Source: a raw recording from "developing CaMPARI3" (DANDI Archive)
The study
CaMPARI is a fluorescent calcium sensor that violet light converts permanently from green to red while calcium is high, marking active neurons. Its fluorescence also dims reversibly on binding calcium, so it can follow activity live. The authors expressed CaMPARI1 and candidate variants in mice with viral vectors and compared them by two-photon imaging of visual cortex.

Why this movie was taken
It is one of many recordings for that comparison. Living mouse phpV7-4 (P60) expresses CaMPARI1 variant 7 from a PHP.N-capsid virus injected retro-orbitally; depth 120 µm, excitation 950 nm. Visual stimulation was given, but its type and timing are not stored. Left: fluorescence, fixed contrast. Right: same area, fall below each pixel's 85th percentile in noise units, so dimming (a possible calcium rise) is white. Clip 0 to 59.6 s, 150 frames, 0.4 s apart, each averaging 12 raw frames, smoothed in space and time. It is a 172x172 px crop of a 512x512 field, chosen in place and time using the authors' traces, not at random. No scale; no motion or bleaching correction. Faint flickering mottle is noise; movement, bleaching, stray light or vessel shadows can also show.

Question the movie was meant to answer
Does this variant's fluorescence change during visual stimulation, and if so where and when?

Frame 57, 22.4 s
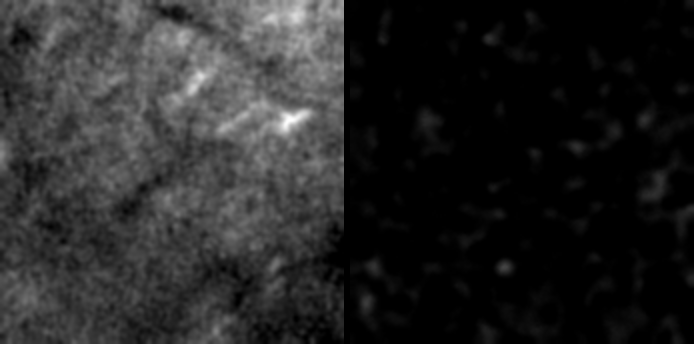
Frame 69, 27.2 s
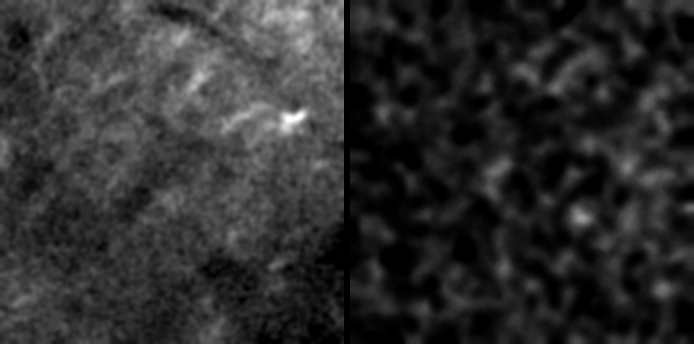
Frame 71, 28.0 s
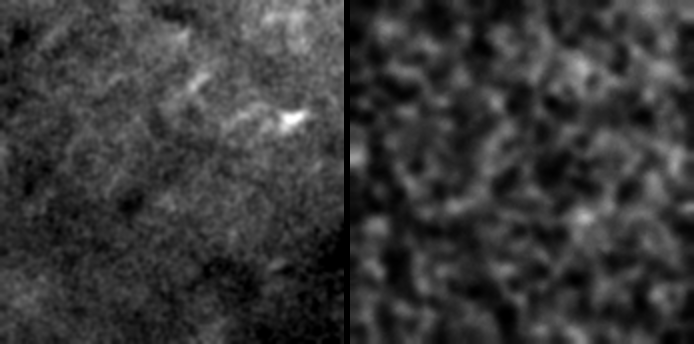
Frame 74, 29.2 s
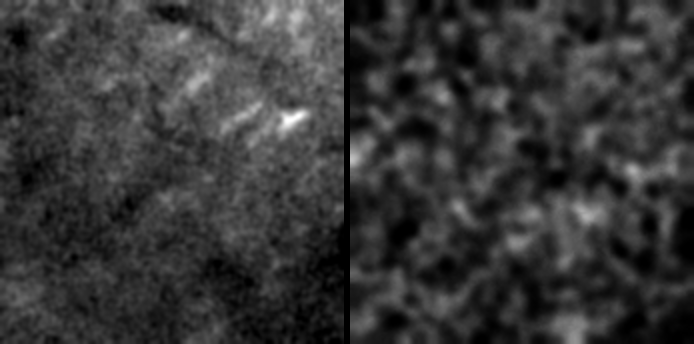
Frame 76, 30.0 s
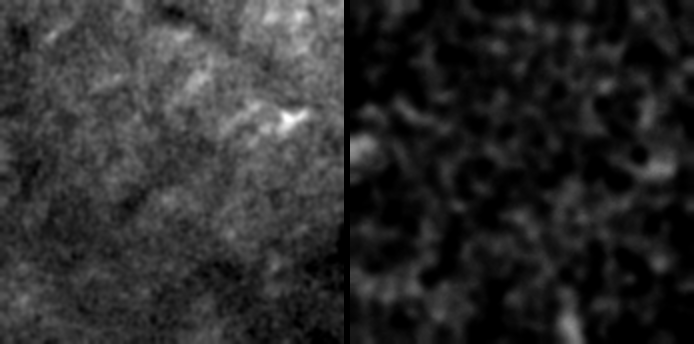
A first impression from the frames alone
One small labelled body dims deeply and reversibly twice in the same place. Seen: the site dims at about 18.8 s and again at 31.6 s, both times with a short tail or curved band. By the earlier notes its core falls about 16% and then 13%, against roughly 3-4% nearby, and it recovers within two to three seconds. Known: this sensor dims when it binds calcium. Inference: a calcium transient in a small soma or an end-on dendrite is the leading reading, because two overlapping events in one labelled object are hard to get from noise. A brief local depth shift or a change in the neighbouring vessel could also hide a small body. The clip was chosen to include a local dip, so the event rate is not representative.

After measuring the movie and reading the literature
Small labelled spot dims twice, probably calcium
In one mouse's visual cortex, one labelled spot too small to be a typical cell body dimmed by about 10% twice within 13 seconds and recovered each time, as this sensor should when calcium briefly rises in a nerve-cell branch, although a tiny local shift in depth could not be tested.

No depth record, calcium-insensitive channel, vessel dye or stimulus timing comes with this movie, so the cause of the dimming is inferred. What is seen is one site with two events.

CaMPARI loses green fluorescence when it binds calcium. A spot 12% brighter than its surround falls to 0.85 and 0.87 of its baseline at 18.8 and 31.6 s, while its annulus sits at 0.95–0.97. Corrected dips are 12% and 8.5%, with half-decays near 1.2–1.3 s, blurred by smoothing.

Averaging twelve frames and smoothing can shape noise into blobs, and the clip was picked to contain a dip. So event 1 proves little alone, and event 2 (z 5.2) only equals the largest random brightening. The evidence is coincidence: the clip's two strongest dips lie within a pixel of each other, and its repeated-dip score is -5.15 against -3.45 in inverted data. A single-plane image could also lose a spot by a depth shift.

Tests of movement are mostly, not wholly, favourable. Whole-field shift and sharpness were steady. Seven of seven other puncta and four of four dark patches did not follow the events. In-plane sliding or blurring large enough to explain event 1 would be about 8 px or over 12 px. Against this, local sharpness dropped 2.5 SD in event 1, a 0.5 px local offset appeared in both events, and the spot ended level with, not below, its surround. A very local depth shift keeps about 17%.

A soma is unlikely: the dimmed area is 8 x 10 px, while three measured somata in other movies were 15–16 px. A dendrite seen end-on or at a branch fits better, by inference. The tails do not show separate branches (p=0.49), and no link to the stimulus was found.

One of five other movies, from the same mouse, has a clear repeated dip, with some sharpness loss at its first event; one is marginal and three do not exceed their inverted data.

The nearest opened paper, PMC9871923, reports V1 neurons dimming by a median of about 10% with CaMPARI1; calcium transients in V1 dendrites are known with GCaMP (PMC6974354). What remains is one likely example, in one mouse, of live dimming in a structure smaller than a soma. It is real as a signal change, probably calcium, and ordinary biology.

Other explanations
1) Very local axial displacement hiding the spot: about 17%. For: the -2.5 SD local sharpness drop and 0.5 px offset; spot contrast fully lost in event 1; no z data. Against: 7 of 7 neighbouring puncta keep contrast, no paired bright/dark lobe. The blur and slide tests are in-plane and do not exclude a depth shift. The spot ends level with its surround, not significantly below it (0.98, SD 0.026), so depth of the dip does not decide. 2) Vessel change or occlusion: about 6%. Against: dark patches |z| at most 1.3 and dark area within about 1.5 SD. 3) Noise plus excerpting for both events: about 4%. Event 1 could be the selected one; event 2 at the same place exceeds inverted data. 4) pH or photoswitching: about 3%, untested. Whole-field dimming at 28–29 s is a separate event removed by the annulus. A small soma instead of a process would still be calcium, but is disfavoured by size.

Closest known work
Nearest opened: PMC9871923, V1, 950 nm, 30 frames/s; CaMPARI cells dim during gratings, CaMPARI1 median -0.105. Same: sensor family, region, sign and size. Differs: segmented cells, local AAV, repeated trials; no neurites in passages read. What is left as new: one candidate single-trial example in a structure smaller than a soma, for variant 7. PMC6202339 (opened): CaMPARI1 unbinds calcium slowly; no live dimming in small processes in the passages read. PMC6974354 (opened): GCaMP6 in V1 layer 5 tufts, sibling branches correlate 0.92, branch-specific events under 3%; positive sensor, identified arbors. PMC6821494 (opened): isolated dendritic events rare, motor cortex, GCaMP. PMC10570384 (opened): CaMPARI photoconversion, PHP.N AAV; mentions dynamic recording. PMC6542986 and PMC7982875 (not opened, search results only): photoconversion snapshots, including dendritic calcium.

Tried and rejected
Different tails mean different branches: -0.041 and +0.033, pair null p=0.07, look-elsewhere p=0.49. Far curved arc in event 1: z -1.4 and -2.0, not established. Stimulus locking: peaks at phases 3.5 and 0.3 s of a presumed 8 s trial, no 8 s power in global fluorescence. Per-pixel noise ranked (109,131) first, z 7.3, above this site at 7.0; pooled noise put it at 4.7. Spot falling below its surround, claimed in my first draft: 0.98, SD 0.026, withdrawn. Soma width of 20 px by eye: measured 15.2–16.4 px, corrected. Co-active sites: correlations 0.65 and -0.65, symmetric. The brightest structure rises slightly relative to the field in event 1 (+1.6 SD), so it does not co-dim. True dF/F unknown, detector offset not removed.

